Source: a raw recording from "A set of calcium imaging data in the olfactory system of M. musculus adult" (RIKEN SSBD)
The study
Two-photon GCaMP imaging in living adult mice of olfactory sensory neurons and mitral/tufted cells under controlled nasal airflow. Series vary airflow rate, odor, dilution, and periodic versus continuous airflow; each movie is one trial.

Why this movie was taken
It is one trial of a concentration series, here acetophenone 1:300 (inferred from the file label). The mouse is tracheotomized, with artificial sniffing at one cycle per 0.6 s (inferred). GCaMP3 reports calcium in olfactory bulb mitral/tufted cells (glomerular dendrites, inferred). Both panels show the same 493 x 24 µm strip, 0.66 µm per pixel, enlarged 3x. Top: lightly smoothed fluorescence, fixed contrast. Bottom: dF/F against the mean of 48-53 s, 4 µm blur, offset not subtracted: black no change, red +30%, yellow +80%, white +150% or more, blue -25%, cyan -50%. Frames are 0.105 s apart, each the mean of 3 scans, covering 48.0-69.8 s of a 73 s recording. Stimulus times are not recorded; onset near 55 s is inferred from other trials' signals. There is no motion or bleaching correction, and the fixed scale can clip strong responses.

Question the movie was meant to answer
Does mitral/tufted cell calcium change with sniffing and with this odor dilution, and if so when, where and in which direction?

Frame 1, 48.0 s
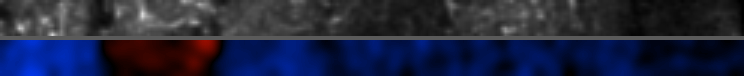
The strip crosses the olfactory bulb's glomerular layer, where mitral and tufted cells spread their tuft dendrites. In mouse, each glomerulus collects axons from sensory neurons expressing one odorant receptor, and their glutamate depolarizes the tufts. Periglomerular and short-axon cells add inhibition within and between glomeruli. GCaMP3 reports the resulting dendritic calcium, slowly and indirectly. From other work, airflow alone can drive sensory neurons, partly mechanically, so tufts can follow the sniff even in clean air, with phases that differ between glomeruli. Here a pump draws air through the nose every 0.6 s, about six frames per cycle, and acetophenone will probably arrive near 55 s.

The bulb is now in its pre-odor state, yet it is not uniform. One patch about 75 µm wide, of glomerular size and filled with bright dendritic processes, sits modestly above its own baseline mean, while the tufts on either side sit below theirs, most deeply in the neighboring bright patch at the strip's end. The sharp border fits separate glomerular units, probably caught at opposite phases of the sniff cycle. One frame cannot separate that from spontaneous activity or lateral inhibition; repetition every 0.6 s would support sniff coupling. The dim far end carries little signal, so its small deviations mean less.

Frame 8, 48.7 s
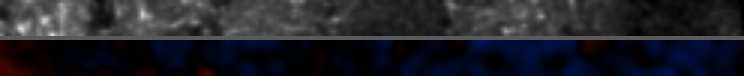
The glomeruli are rising and falling once per pump cycle, as expected if airflow alone drives them. The end glomerulus climbs from well below its mean to clearly above it in about 0.2 s, falls back, and by 48.6 s the whole strip nearly repeats the 48.0 s pattern, including the neighboring patch that is high while the others are low. That 0.6 s return supports sniff coupling, though it is one cycle. By 48.7 s the end tufts are recovering again.

The phases differ between glomeruli. The end glomerulus is highest at 48.2 s, most other tufts follow within about 0.1 s, and a zone about 30-40 µm wide beside the dim end is still raised at 48.5 s, when the rest have fallen. The neighboring patch runs roughly opposite, lowest at 48.3 s. The early tufts are probably driven most directly by sensory axons; later sensory input or periglomerular inhibition could delay the others. Tissue pulsation could add shared swings, but processes stay in place and glomerulus-sized opposite signals argue against it as sole cause.

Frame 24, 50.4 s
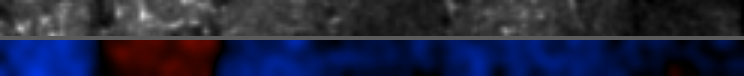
The glomeruli stay locked to the pump for about three more cycles, turning the earlier single repeat into good evidence for sniff coupling. Tufts in the end glomerulus are low at 49.3, 49.9 and 50.4 s and high at 49.6 and 50.1 s, as a 0.6 s rhythm predicts. Its bright processes dim visibly between 50.1 and 50.4 s.

The neighboring glomerulus keeps its opposite phase, high at 49.3 and 50.4 s and low at 49.6 and 50.1 s, with the switch confined to its borders. Its sensory axons may respond later in the airflow cycle, or inhibition may hold its mitral and tufted cells back until the others quiet; calcium alone cannot tell. Elsewhere, tufts past mid-strip are strongest at 49.6 s, when the end glomerulus is only mildly raised, suggesting a slight lag.

The deep trough at 50.4 s probably reflects sampling close to the minimum. Values below the mean show lower calcium between bursts, not necessarily hyperpolarization. Nothing yet suggests odor.

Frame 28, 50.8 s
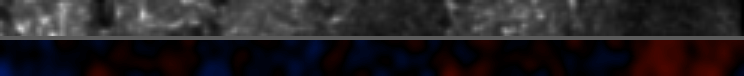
The glomeruli run through most of another sniff cycle, and they recruit in a staggered order. The end glomerulus recovers first: its tufts go from a deep trough at 50.4 s to near their mean at 50.5 s, while tufts past mid-strip are still low. It peaks at 50.6 s with the mid-strip tufts; those past mid-strip stay raised through 50.7 s as it declines, and by 50.8 s nearly all are back near their means.

The dim end is the exception, strengthening to about 9% at 50.7 s and still clearly raised at 50.8 s. That signal fills about 70 µm coherently, so my early caution about this region was too strong: it probably holds a glomerulus of its own, although its low baseline fluorescence exaggerates dF/F. It runs about 0.1 s behind the end glomerulus here, but in the preceding cycles it lagged by less than that to about 0.1 s, so it is only slightly late.

The opposite-phase neighbor fades, dips at 50.6-50.7 s and recovers as the end glomerulus falls. Different sensory-axon timing or inhibition could each set these lags. There is still no sign of odor.

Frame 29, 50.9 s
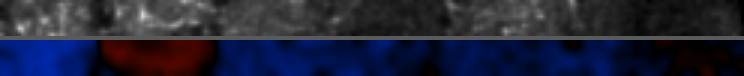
Most of the bulb's tufts now enter the quiet part of the sniff cycle, while the opposite-phase glomerulus becomes active. Within 0.1 s the end glomerulus drops from near its mean to well below it, and its bright processes dim. Tufts from mid-strip onward fall more weakly. This trough comes about when the 0.6 s rhythm predicts, so it needs no odor. The dim end also falls, but from a raised level only to near its mean, keeping its small lag in this cycle.

The neighboring glomerulus rises above its mean across nearly its full width, about 75 µm, and stops sharply at its borders. Its rise implies renewed calcium entry into those dendrites, probably from late sensory drive or release from inhibition as the surrounding tufts quiet. GCaMP3 normally decays slowly, so slight focal movement might add to so quick a shared fall, but it would not easily explain this glomerulus-bounded rise.

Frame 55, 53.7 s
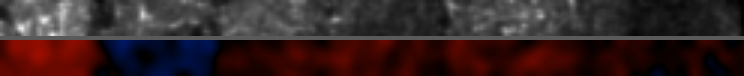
The bulb stays locked to the pump for roughly four and a half more cycles, with no sign of odor. Moments 1.8 s, or three cycles, apart look alike: the end glomerulus is low and its neighbor high at 50.9 and 52.7 s, while both reverse at 51.9 and 53.7 s. The neighbor peaks about half a cycle, 0.3 s, after the end glomerulus in cycle after cycle, so its opposite phase is a stable property, whether set by sensory-axon timing or by inhibition.

The cycles are not identical. At 51.9 s, tufts just beyond the neighbor rise as strongly as the end glomerulus, to about 14% across some 65 µm, then reach only about 5% at 53.7 s, suggesting a separate glomerulus whose drive or inhibition varies from sniff to sniff. At 53.3 s, tufts in and past mid-strip are still slightly raised when the end glomerulus has already dropped below its mean, so they trail it on the fall as they did on the rise at 50.5 s. The dim end's rhythm is weak here, and it mostly sits a few percent below its mean between 51.4 and 53.5 s, so its timing is hard to read.

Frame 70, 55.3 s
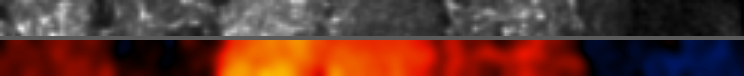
Odor drive has probably reached the bulb, recruiting mitral and tufted cells in some glomeruli far more than others. The sniff rhythm keeps its usual modest size through 55.2 s. By 55.3 s, one frame later, the roughly 65 µm glomerulus just beyond the opposite-phase one rises about 50%, and the next zone, about 80 µm wide, about 40%. Tufts past mid-strip rise roughly 20%. One cycle earlier, at 54.7 s, these tufts sat slightly below their means, so the pump alone does not explain the jump.

Acetophenone probably activates receptors whose sensory axons converge here; their glutamate would depolarize the tufts and let calcium in. The sharp edge of the strongest response supports the earlier idea of a separate glomerulus, and its whole dendritic neuropil brightens in place, arguing against movement. The end glomerulus is only about 14% above its mean, but its rhythm predicts a value well below the mean at this moment, so it may be joining early too. Its neighbor is near its mean. The dim end is low, as at 54.7 s, so this is not yet evidence of odor-evoked suppression.

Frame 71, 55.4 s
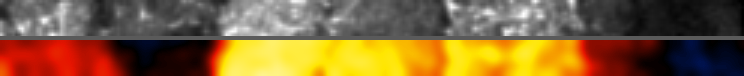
Acetophenone drive is building steeply within this one sniff, and the recruited mitral and tufted cells now far exceed any pump-driven swing seen before. In 0.1 s the glomerulus just beyond the opposite-phase one climbs from about 50% to 100%, and the next zone from about 40% to 80%. Tufts past mid-strip gain about as much, from roughly 20% to 70%, so they start later but rise as steeply. Their sensory axons may reach threshold later, or local inhibition may briefly delay them.

The opposite-phase glomerulus stays near its mean despite strong activity right beside it, a boundary that argues against movement or stray neuropil light. Its receptor may bind acetophenone weakly, or inhibition may hold its tufts down; its usual sniff phase would also keep it low now. The end glomerulus reaches about 26%, almost twice its pre-odor sniff peak of about 14%, so odor is probably driving it too, though weakly. Tufts bordering the dim end reach about 17%, while the dim end stays near its mean and is not yet recruited.

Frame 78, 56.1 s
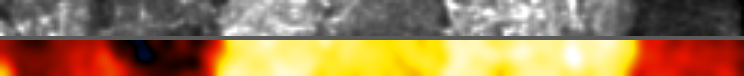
Acetophenone's second sniff recruits the far half of the strip more strongly. The glomerulus beyond the opposite-phase one peaks at 140% or more near 55.8-55.9 s, partly beyond the measurable range, then eases to about 115%. Tufts past mid-strip reach about 100% at 55.5 s, dip below 80%, then step to nearly 130% at 56.0 s, about 0.6 s after their first surge. The 30-40 µm zone beside the dim end climbs from about 35% to over 100% in 0.3 s, and the dim end reaches roughly 25%. Drive probably accumulates with each inhalation, as odor builds up and GCaMP3 decays slowly between sniffs.

The opposite-phase glomerulus dips only about 5% at 55.7 s and then peaks at 56.0-56.1 s, some 0.2 s later than its own rhythm predicts and together with the tufts past mid-strip. That looks more like a change in timing than like lateral inhibition of its tufts, although one pulse of about 7% is thin evidence.

Odor also shifts the end glomerulus: it climbs to about 43% by 55.7 s, its expected trough. It then declines to about 18% at 56.1 s, near its expected peak, perhaps through delayed inhibition or early adaptation.

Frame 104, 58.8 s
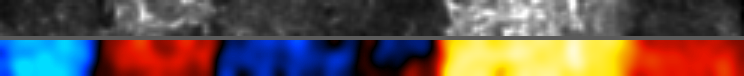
Acetophenone now splits the strip into sniff-driven, transient and suppressed glomeruli. Mitral and tufted cells past mid-strip pulse with every inhalation, from about 75-90% between sniffs to about 130%, so odor drive there clearly persists. Yet the first strong responder falls from above 100% to about 28% by 57.1 s, reaches baseline near 57.5 s and sinks to about -15%; the zone beyond it follows, reaching baseline near 58.1 s. Odor leaving cannot explain that while others still fire; sensory adaptation or feedback inhibition probably does.

The end glomerulus reaches baseline at about 56.5 s and sinks to roughly -45% by 58.8 s, its processes almost disappearing and its sniff ripple dying out. This low spans several sniffs, so it is suppression. In other work, suppressed mitral/tufted calcium usually came with reduced glutamate input (PMC8059884), so weaker sensory drive is a good candidate beside inhibition. Sharp borders argue against focus drift.

The opposite-phase glomerulus is now excited, and it has changed phase: it pulses from about 10% to 35-40% each sniff, peaking with the tufts past mid-strip (57.2, 57.8, 58.4 s) instead of half a cycle after the end glomerulus's old peak. Odor-driven sensory input probably now sets its timing. The dim end pulses up to about 65%, 0.1 s behind.

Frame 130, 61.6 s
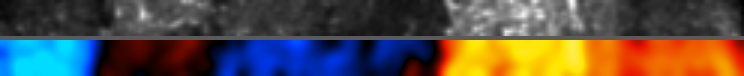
Excitation starts to weaken after about 60.2 s while suppression holds. The mitral and tufted cells past mid-strip still pulse with each inhalation, but their sniff peaks decline from about 130% at 59.0 s and 122% at 60.2 s to 101% at 61.4 s, and the troughs between them from above 90% to about 65%. The opposite-phase glomerulus keeps peaking in step with them, its pulses holding near 35-40% until 60.8 s and shrinking to about 22% at 61.4 s. Both decline from sniff to sniff, so odor may be clearing, or sensory axons adapting; without stimulus times I cannot tell.

The dim end pulses strongly too, between about 35% and 75%, its peaks trailing those past mid-strip by roughly 0.1 s. Its largest pulses come at 59.7-60.3 s and fall to about 55% by 61.5 s, so its drive also arrives sniff by sniff and is weakening.

The end glomerulus stays near -45% with its sniff rhythm abolished. The first responder, at about -17%, and the zone beyond it, near -8%, show almost no rhythm either. This suppression does not ease as excitation fades, so it may be maintained by lasting inhibition or loss of sensory drive, or its calcium may be at a floor.

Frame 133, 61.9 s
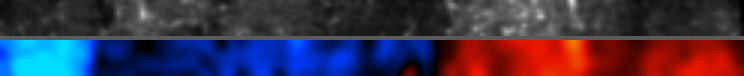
The still-excited mitral and tufted cells are losing calcium quickly, so their excitatory drive probably stopped or dropped sharply. The tufts past mid-strip fall from about 75% to 26% in 0.3 s, and the dim end from about 50% to 22%. GCaMP3's slow decay leaves little room for much new calcium entry. A sniff trough is due about now and probably contributes, but the fall goes well below the preceding trough of about 65% and continues the decline seen since 60.2 s; only the next inhalation can show whether the odor has gone. One bright process, about 10 µm wide, lags near 40%, so its calcium may clear more slowly or its input last longer.

The opposite-phase glomerulus slips from slightly above its mean to about -10%. During the odor it pulsed with the tufts past mid-strip, and it now falls with them, so it is probably losing the same excitation. The end glomerulus stays near -45% and the early responders mildly negative, so suppression is outlasting the steepest loss of excitation, with no rebound yet.

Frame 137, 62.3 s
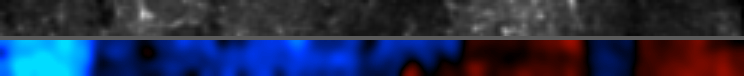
The expected inhalation barely revives the excited mitral and tufted cells, so acetophenone drive has probably fallen sharply, or sensory axons or inhibition no longer let much of it through. Past mid-strip, where a sniff peak is due near 62.0-62.1 s, the tufts keep falling from about 26% to 6%, with only a brief slowing at that time. That looks mostly like calcium clearance and GCaMP3 decay with little new entry. One weak sniff cannot show that drive has ended. The bright process that lagged also drops, from about 40% to 10%.

The dim end behaves differently: it holds near 20-25% with a small lift at 62.1 s, then falls to about 11%. A weak sniff input probably sustains it, though slower clearance would look much the same.

The roughly 30 µm zone between them goes from slightly raised to about -6% between sharp borders. Because its baseline includes sniff-driven calcium, this could be loss of that activity or active inhibition. The end glomerulus stays near -45% and the early responders mildly negative, so suppression is outlasting excitation.

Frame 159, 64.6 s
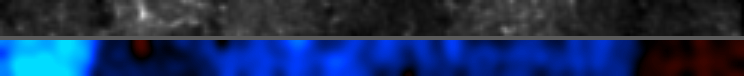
The mitral and tufted cells past mid-strip make one more brief burst, then fall silent, while two other glomeruli carry on following the pump. The tufts past mid-strip rise from about 6% to 23% at 62.5-62.6 s, near a predicted sniff peak, are back at their mean by 63.1 s and sit near -10% from 63.4 s, with hardly any ripple. Residual acetophenone could have caused that pulse; the missing response afterward suggests sensory adaptation or inhibition now blocks ordinary sniff input too.

The opposite-phase glomerulus has regained its own rhythm. It peaks near 63.0, 63.6 and 64.1 s, close to its pre-odor timing instead of its timing during odor, with swings nearly as large as before but around a level several percent below its old mean. The dim end also pulses each sniff, to about 7-13%, at its old phase and size. Odor therefore changed the neighbor's timing only while it was driving the bulb.

The end glomerulus stays near -45%, its sniff ripple absent even relative to the fluorescence that remains. Tissue movement would still modulate that remainder, so its earlier rhythm was probably calcium. Uncorrected bleaching could explain some of the shallow, widespread deficit, but not this deep, sharply bounded one.

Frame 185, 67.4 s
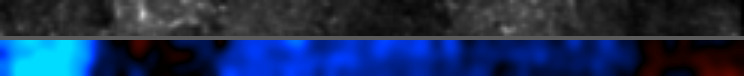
The bulb remains divided: sniff input still reaches some glomeruli while suppression silences others. The dim end pulses each cycle, reaching about 8-12% near 65.1, 65.8, 66.4 and 66.9 s and returning near its mean between. The opposite-phase glomerulus peaks just as regularly near 64.8, 65.4, 66.0, 66.6 and 67.1 s, about 0.2 s after the dim end, as before the odor. Its average also climbs, with peaks going from about -2% to 14% and then 9%, so its baseline is recovering along with a steady rhythm.

The end glomerulus stays near -45%, and the early responders near -20% without a rhythm. Past mid-strip, the tufts hover near -10% with a ripple of only a few percent, highest at 66.0, 66.6 and 67.2 s. That is in step with the opposite-phase glomerulus, the reverse of their pre-odor relation, so it is not a simple return of their old sniff response; it is small enough that slight movement could contribute. Continuing airflow drive next to silent glomeruli points to glomerulus-specific adaptation or lasting inhibition. The regions at or above baseline also weaken my suggestion of uniform bleaching, though uneven bleaching remains possible.

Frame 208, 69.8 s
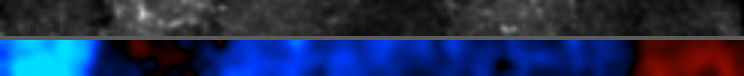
Two glomeruli keep following the sniff, while suppression holds elsewhere. The opposite-phase glomerulus peaks once per pump cycle, at 67.7, 68.3, 69.0 and 69.6 s, near its pre-odor timing, and its peaks grow from about 6% to 15%. It falls back toward its mean between them. The dim end pulses to about 6-8% near 67.5, 68.1 and 68.7 s and to about 13% at 69.4 and 69.8 s, leading the other by roughly 0.2 s, so the two keep different phases.

The end glomerulus stays near -45% and the early responders near -20% throughout, with no sniff rhythm. Tufts past mid-strip stay near -10%; their ripple of about 2-3% still peaks with the opposite-phase glomerulus, not at its own old phase. Since the pump still drives other glomeruli, lost airflow cannot explain the silence. Lasting adaptation of particular sensory axons, or persistent inhibition, probably does, though calcium cannot separate them. Presynaptic GABA-B inhibition is the less likely form: in anesthetized mice, odor suppression of mitral/tufted calcium survived GABA-B block (PMC8578712). It has not recovered by 69.8 s, about 14 s after the inferred odor response began.

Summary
Sensory axons drive mitral and tufted tufts within glomeruli, while local inhibition and adaptation probably shape how long that drive lasts. Before odor (48.0-55.2 s), every glomerulus followed the 0.6 s pump cycle. Most peaked within about 0.1 s of the end glomerulus, the dim end slightly late; one glomerulus ran half a cycle apart, so it has its own sniff timing.

From about 55.3 s, presumed acetophenone drive recruited the early responders beyond the opposite-phase glomerulus, then the tufts past mid-strip, which exceeded 100% by 56.0 s; the dim end rose later. The early responders returned to baseline at 57.5-58.1 s and then went negative. Tufts past mid-strip, the dim end and the opposite-phase glomerulus instead pulsed with every sniff until about 61.4 s, and the opposite-phase glomerulus now peaked together with the tufts past mid-strip. The end glomerulus rose to about 43%, then fell to about -45% by 58.8 s and stayed there without a rhythm. After a last small burst past mid-strip at 62.6 s, the opposite-phase glomerulus was back at its old phase by 63.0 s; it and the dim end followed the sniff to 69.8 s. Other tufts remained below their sniffing baseline, nearly silent.

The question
The movie answers it partly. Sniff coupling is clear: calcium cycles at the pump rhythm before odor, with opposite signs in neighboring glomeruli (48.0, 50.9 s; reversed at 51.9, 53.7 s). Movement is an unlikely cause, because the end glomerulus loses its ripple, from about a fifth of its fluorescence to under one percent, while its processes stay in place. An odor-like response is also clear in time, place and direction: a rise from about 55.3 s across most of the strip (56.1 s), then sniff-by-sniff excitation past mid-strip beside suppression in the end glomerulus (58.8-61.6 s), and lasting suppression (69.8 s). Attributing it to acetophenone at 1:300 remains inference, because stimulus times are missing and one trial has no blank, repeat or other dilution. Calcium also cannot separate inhibition from lost sensory input.

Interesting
1. The end glomerulus loses nearly half its baseline fluorescence and its sniff rhythm for over 10 s. Airflow-evoked sensory firing helps maintain resting glomerular calcium in awake mice (PMC13116878), so odor may silence this glomerulus by adapting its sensory neurons. In other work, suppressed mitral/tufted calcium usually came with reduced glutamate (PMC8059884) and survived GABA-B block (PMC8578712), which favors lost drive over presynaptic inhibition. The suppression is well supported, its cause is not. Clean-air trials, longer recordings and sensory-axon or glutamate imaging would help.

2. Early responders collapse within about 2 s while tufts past mid-strip keep pulsing for about 6 s. Glomeruli may adapt, or recruit inhibition, at different rates. The difference is clear in this trial; its reproducibility is unknown. Repeated dilutions with paired sensory-axon and mitral/tufted imaging could locate it.

3. The opposite-phase glomerulus barely joins the first odor surge, then pulses at a different sniff phase during odor and returns to its own phase afterward. Odor-driven input may arrive at a different moment than its airflow-driven input, or inhibition may set its resting phase. The phase change repeats over several sniffs, but its mechanism is open. Changing pump rate or airflow direction, and blocking local inhibition, could separate them.

